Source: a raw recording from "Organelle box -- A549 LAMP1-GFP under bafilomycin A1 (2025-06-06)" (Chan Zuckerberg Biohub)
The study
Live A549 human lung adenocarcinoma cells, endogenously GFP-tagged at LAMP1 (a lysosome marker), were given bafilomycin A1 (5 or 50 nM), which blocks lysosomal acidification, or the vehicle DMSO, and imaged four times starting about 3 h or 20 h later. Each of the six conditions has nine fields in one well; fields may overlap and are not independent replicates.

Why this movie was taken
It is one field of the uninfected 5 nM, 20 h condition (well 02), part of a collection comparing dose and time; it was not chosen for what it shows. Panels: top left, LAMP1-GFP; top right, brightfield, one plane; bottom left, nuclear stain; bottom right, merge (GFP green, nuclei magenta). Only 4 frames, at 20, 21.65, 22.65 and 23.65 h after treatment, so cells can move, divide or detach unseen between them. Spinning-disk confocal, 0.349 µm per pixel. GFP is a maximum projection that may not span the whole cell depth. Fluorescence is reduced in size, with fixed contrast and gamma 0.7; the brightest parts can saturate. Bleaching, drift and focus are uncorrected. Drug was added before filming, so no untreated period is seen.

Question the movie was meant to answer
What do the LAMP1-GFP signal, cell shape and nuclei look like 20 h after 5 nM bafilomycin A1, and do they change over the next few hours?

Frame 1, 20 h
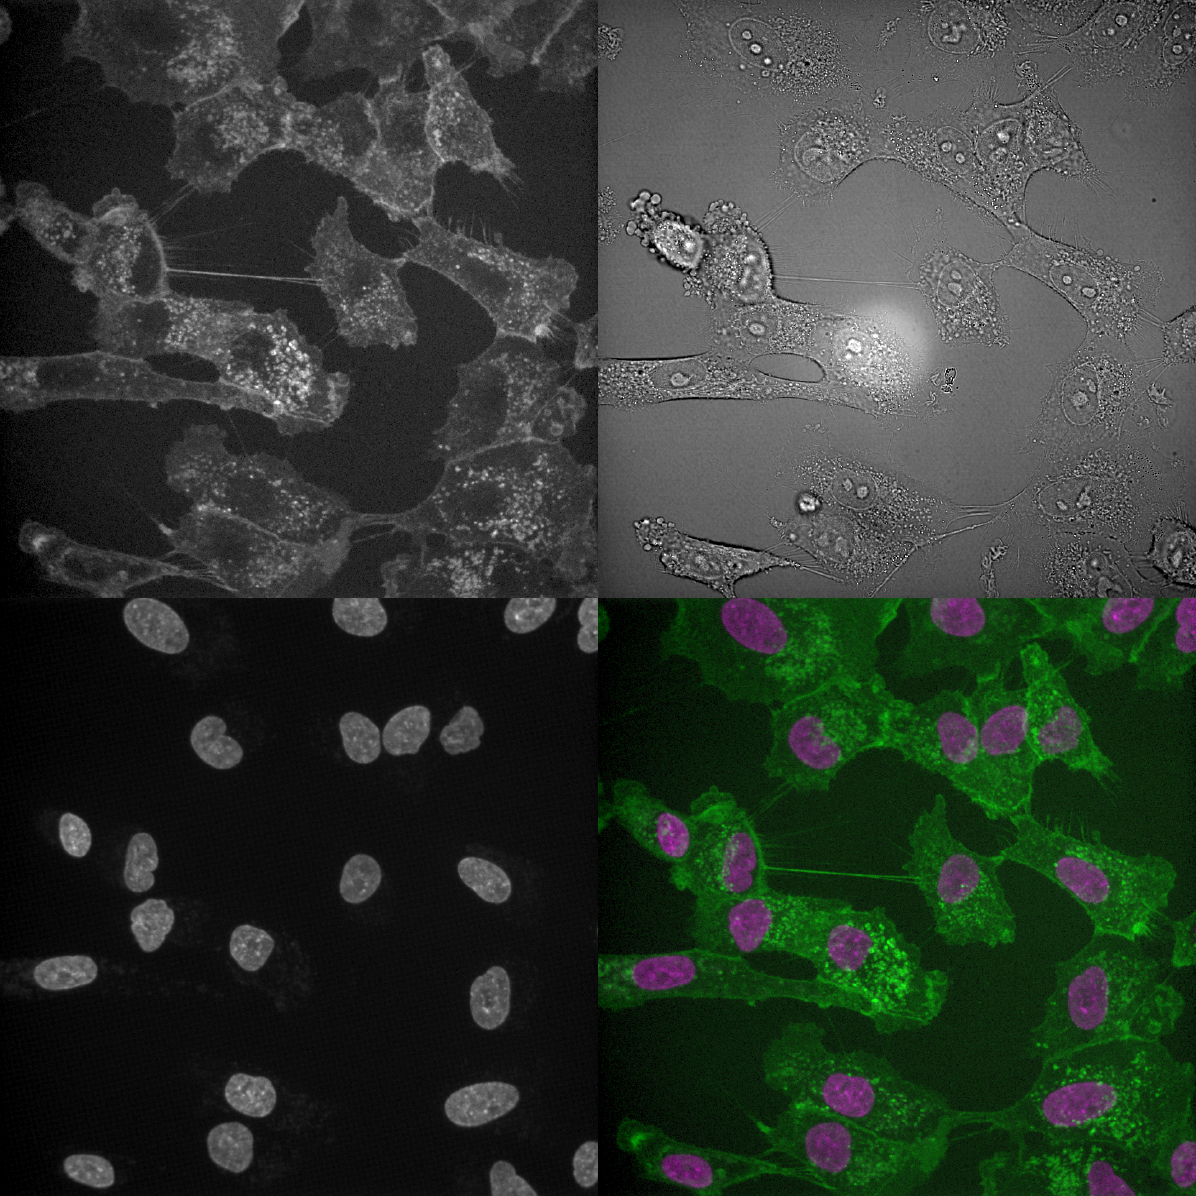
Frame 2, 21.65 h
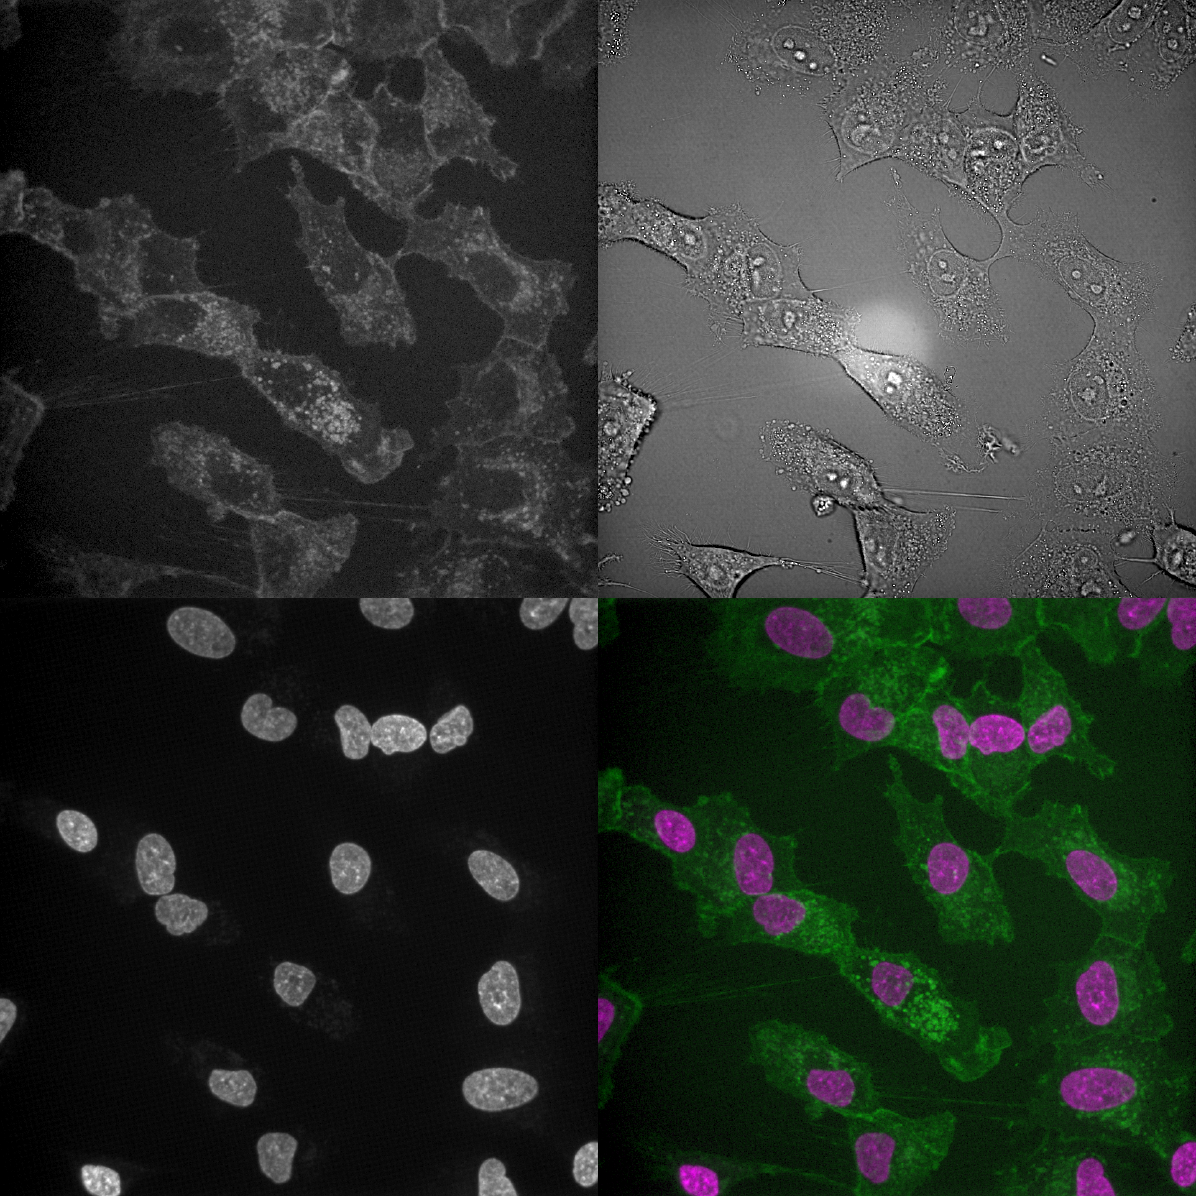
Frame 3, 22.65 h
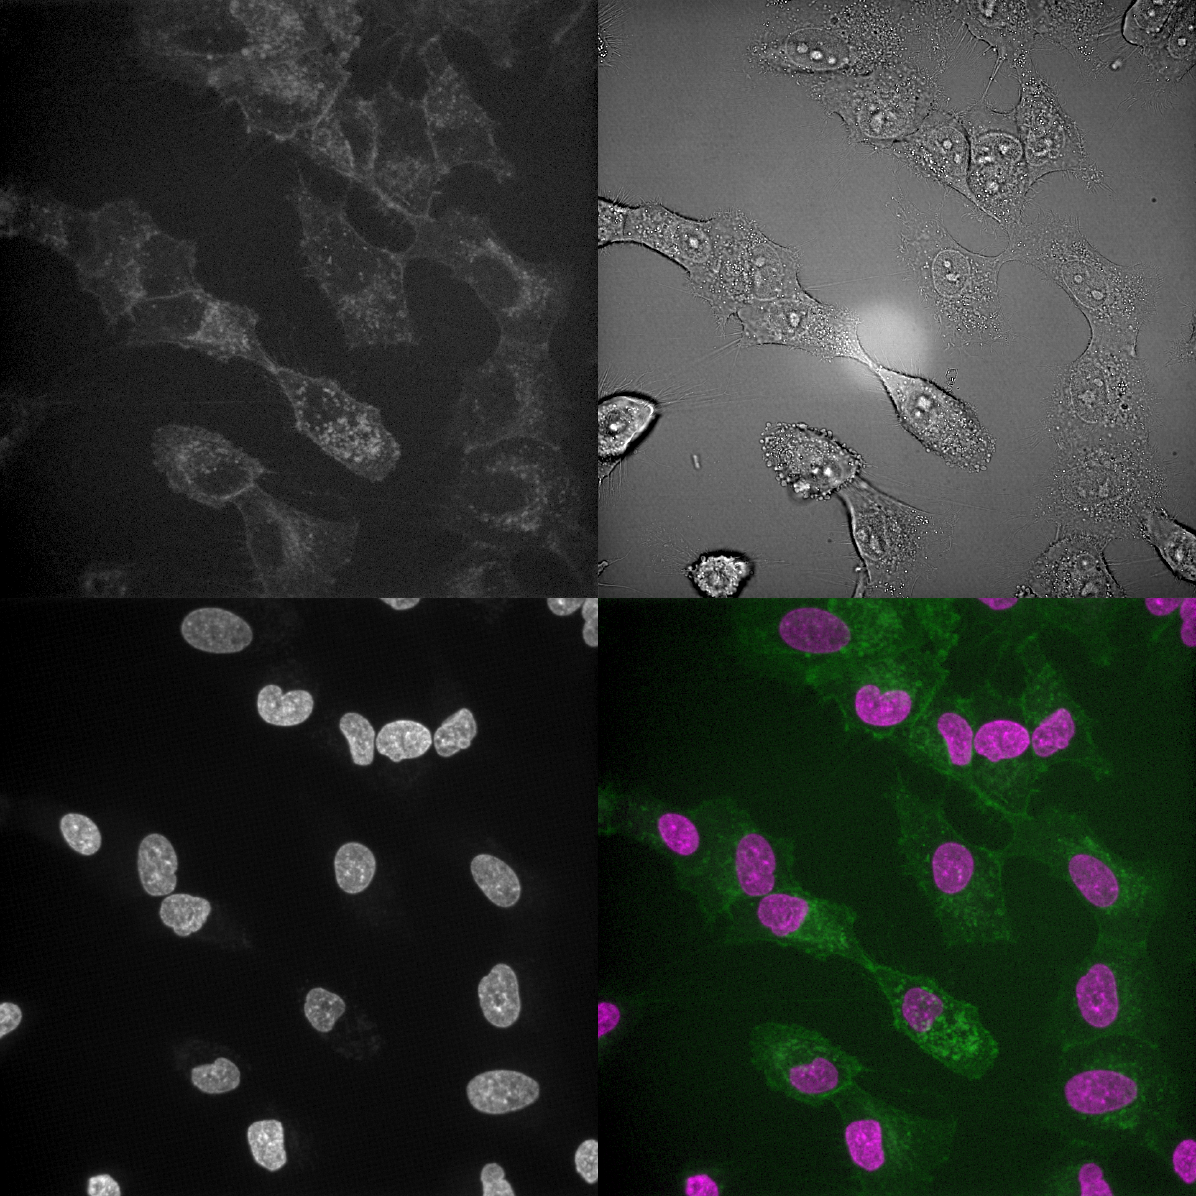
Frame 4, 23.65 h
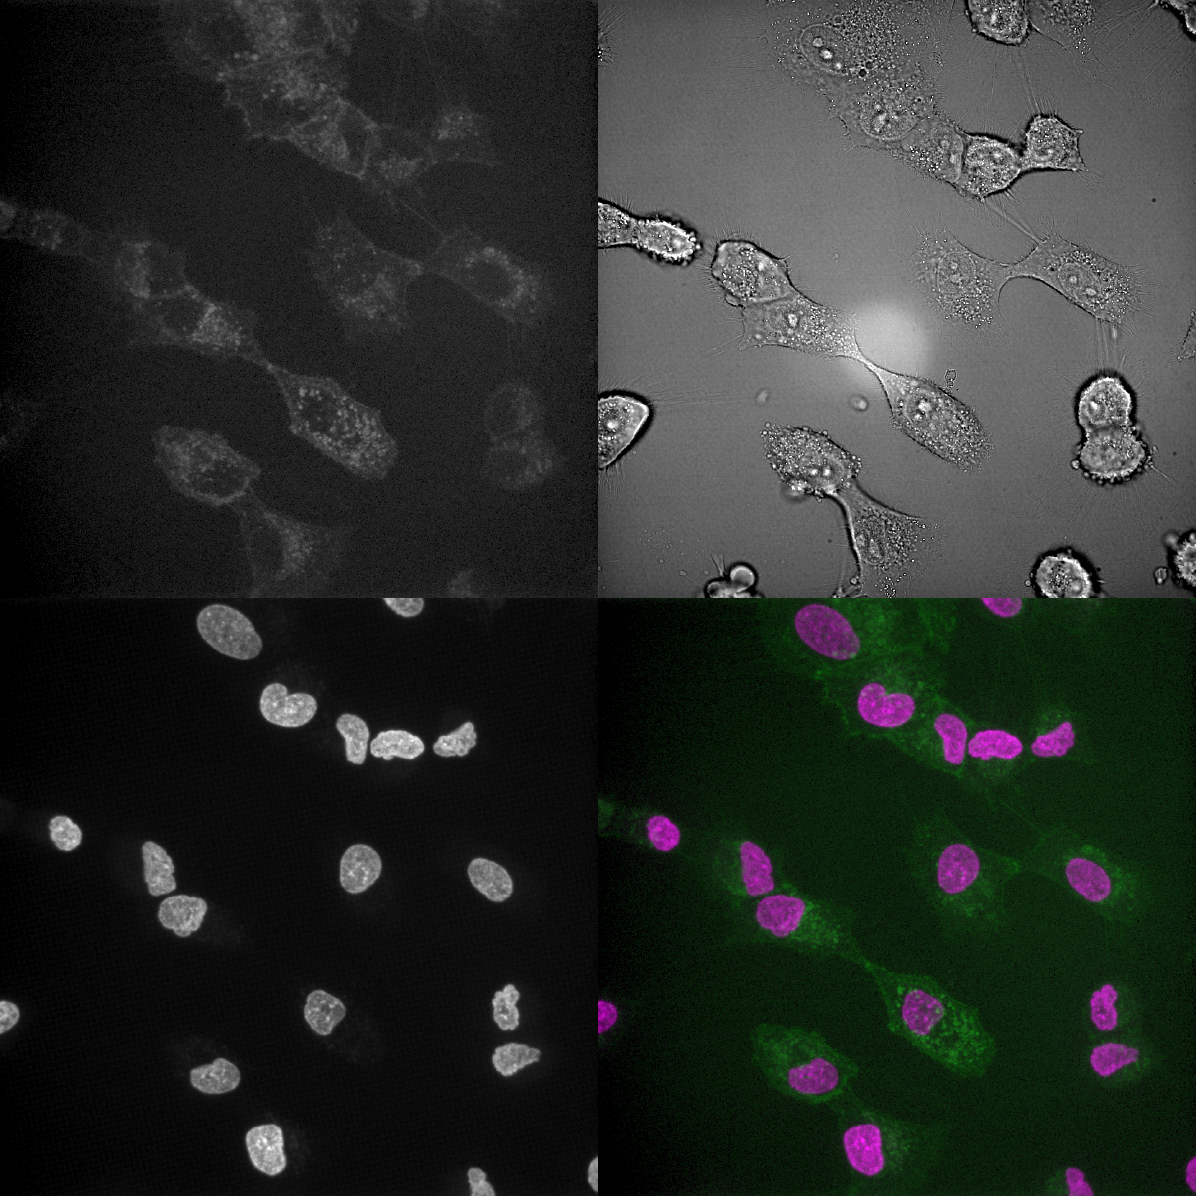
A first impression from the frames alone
Late rounding may run in inverse order to bafilomycin dose, suggesting V-ATPase block protects cells from an imaging or culture stress. In this 5 nM field about half the cells are contracted or rounded by 23.65 h. The notes record nearly all cells rounding in a vehicle field and flat cells in a 50 nM field. The notes concluded only that the drug is not needed. The order vehicle > 5 nM > 50 nM would go further and suggest protection. Bafilomycin is known to stop weak bases accumulating in acidic organelles. One guess is that cells with acidic lysosomes trap dye or other photosensitiser and suffer more when illuminated. Other guesses are that the drug slows the contractile or death response, or that wells differ in density, temperature or imaging order. These are single fields in single wells, and the comparison fields are not shown here.

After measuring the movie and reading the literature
Does a lysosome-blocking drug protect cells during filming?
In the three 20-hour fields, 18 of 23 cells rounded up without the drug, 6 of 14 at the low dose and 1 of 33 at the high dose, but with one field and one well per dose, and no such order at 3 hours, protection by the drug cannot be told apart from a difference between wells.

First, what is missing. Deciding between drug and well needs replicate wells in shuffled positions; deciding on light needs unexposed fields. Neither exists here. At 20 h each dose has one well, and I examined one field of each.

Bafilomycin A1 stops lysosomes acidifying. The first reader suggested that more drug meant less rounding. Seen: at 20 h this order is in the pixels. The DMSO field goes from mostly spread to mostly round by 23.65 h, the main 5 nM field rounds partly and the 50 nM field stays mostly spread. On shuffled unlabelled crops 18/23, 6/14 and 1/33 cells are rounded, and tracked nuclei end at 0.60, 0.77 and 1.02 of their starting area. The DMSO to 5 nM step is weak (p = 0.04 and 0.07), and cells in one field are not independent. Rounding is read from single-plane brightfield, so projection cannot produce it; selection of one field in nine could.

The 3 h set does not repeat it: 0/22, 4/23 and 3/21. This counts against a general protective effect, but narrowly. The vehicle cells there were hardly stressed, and LAMP1 was visibly altered by drug only at 20 h, so delayed protection could be missed.

Evidence for a well difference is that one DMSO well rounds and the other does not, with similar GFP loss. The 20 h DMSO field also shows early dye brightening, 2.6-fold between frames 1 and 2 with little change in nuclear area, against 1.08-1.15-fold at 3 h. Focus does not explain this. Live DNA dyes can load slowly and be toxic. Yet this gain also follows dose at 20 h, so it does not separate drug from well.

Two results go against my preferred reading. At matched crowding, 9/13 DMSO and 0/17 50 nM nuclei shrink, so density alone is not the answer. Dye outside nuclei rises most in the field that rounds most, as trapping would predict; but it looks diffuse and hardly correlates with LAMP1 puncta.

Published work points both ways: bafilomycin protected iron-stressed hepatocytes and worsened nanoparticle injury in A549. The record has no paper.

Verdict: the order is real in these three 20 h fields; its cause is untested. I put a well-level stress at about 50%, delayed protection at about 25%, and the rest on field sampling, density and light.

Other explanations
1. Protection by bafilomycin after long treatment (about 25%). For: order and size at 20 h; survives density matching (9/13 vs 0/17); LAMP1 punctateness falls with dose at 20 h (0.54, 0.34, 0.29) but not at 3 h (0.53, 0.58, 0.59), so the 3 h set may miss a delayed effect. With 0/22 rounded in 3 h DMSO there was also almost no stress to protect from. Against: one field and well per dose; no replicate.
2. Dye or photosensitiser trapped in acidic lysosomes (about 5%, part of rival 1). For: dye outside nuclei rises most in DMSO 20 h between frames 1 and 2 (6.6 to 24.5 grey units above background; 3.6-5.8 to 3.6-10.4 at 3 h). Against: that signal looks diffuse and hardly correlates with LAMP1 puncta (0.06-0.11); larger dye gain goes with less shrinkage in that field (rho 0.48 with area ratio, p=0.03 uncorrected); 3 h DMSO cells did not round. Lysosomal pH was not measured.
3. Cell density (about 8%). For: 50 nM 20 h is the densest. Against: the matched counts above; neighbour number does not predict shrinkage. The 5 nM field has too few crowded cells to match.
4. Field sampling within a well (about 12%): untested.
5. Unequal light or overlapping exposure (about 5%). Against: equal GFP loss, though GFP bleaching does not measure DAPI-channel light. For: in the main movie nuclei farther from centre shrank more (rho -0.81, n=11); not in DMSO 20 h (+0.15).
Mitosis does not explain the DMSO 20 h field: nuclei shrink and deform without dividing.

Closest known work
Nearest opened: PMC4707336: bafilomycin A1 (100 nM, 4 h) blocked injury of mouse hepatocytes by ethanol and excess iron, by lowering reactive lysosomal iron. Same: V-ATPase block protects from a stress. Differs: stress, cell, dose, duration; biochemical assays. Left as new if true: dose-ordered protection of A549 from rounding during live imaging.
PMC4709927 (opened): in A549, 200 nM bafilomycin increased silver-nanoparticle death; opposite direction.
PMC12738901 (opened): near-UV and blue light stress CHO and HeLa; separates mitotic from stress rounding; no V-ATPase block in passages read.
PMC8718804 (opened): blue light reduces PC3 motility.
PMC6123973 (opened): Hoechst 33342 takes about 100 min to saturate live H322 cells, is effluxed to varying degrees and can be cytotoxic; the dye here is unnamed.
PMC10629085 (opened): UVA death of ARPE-19; in passages read, bafilomycin serves to measure autophagic flux.
PMC5658329 (opened): acridine orange photodamage; no bafilomycin text found.
PMC5703614 (opened): V-ATPase inhibitors reorganise F-actin in PC-3.
PMC5109251 (abstract only): nanomolar bafilomycin is cytotoxic in liver cancer cells.
No paper found on bafilomycin reducing rounding during live imaging (8 topical searches).

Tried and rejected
Brightfield contrast fraction as rounding score: depends on focus and cell cover. Dark-rim percentile per nucleus: near 1 in most fields. Nuclear-area ratio kept because it separates blind-scored rounded from flat cells. Per-cell correlations (36 tests, small n) are leads only. Density as sole cause of the DMSO to 50 nM difference, and focus as cause of the dye rise, were tested and disfavoured. My first reading, that the order is an artefact and protection unsupported, was too strong and is withdrawn: the well effect is as untested as protection. Folders for two more well-02 fields existed on disk but were not read, because the five permitted openings were already spent.

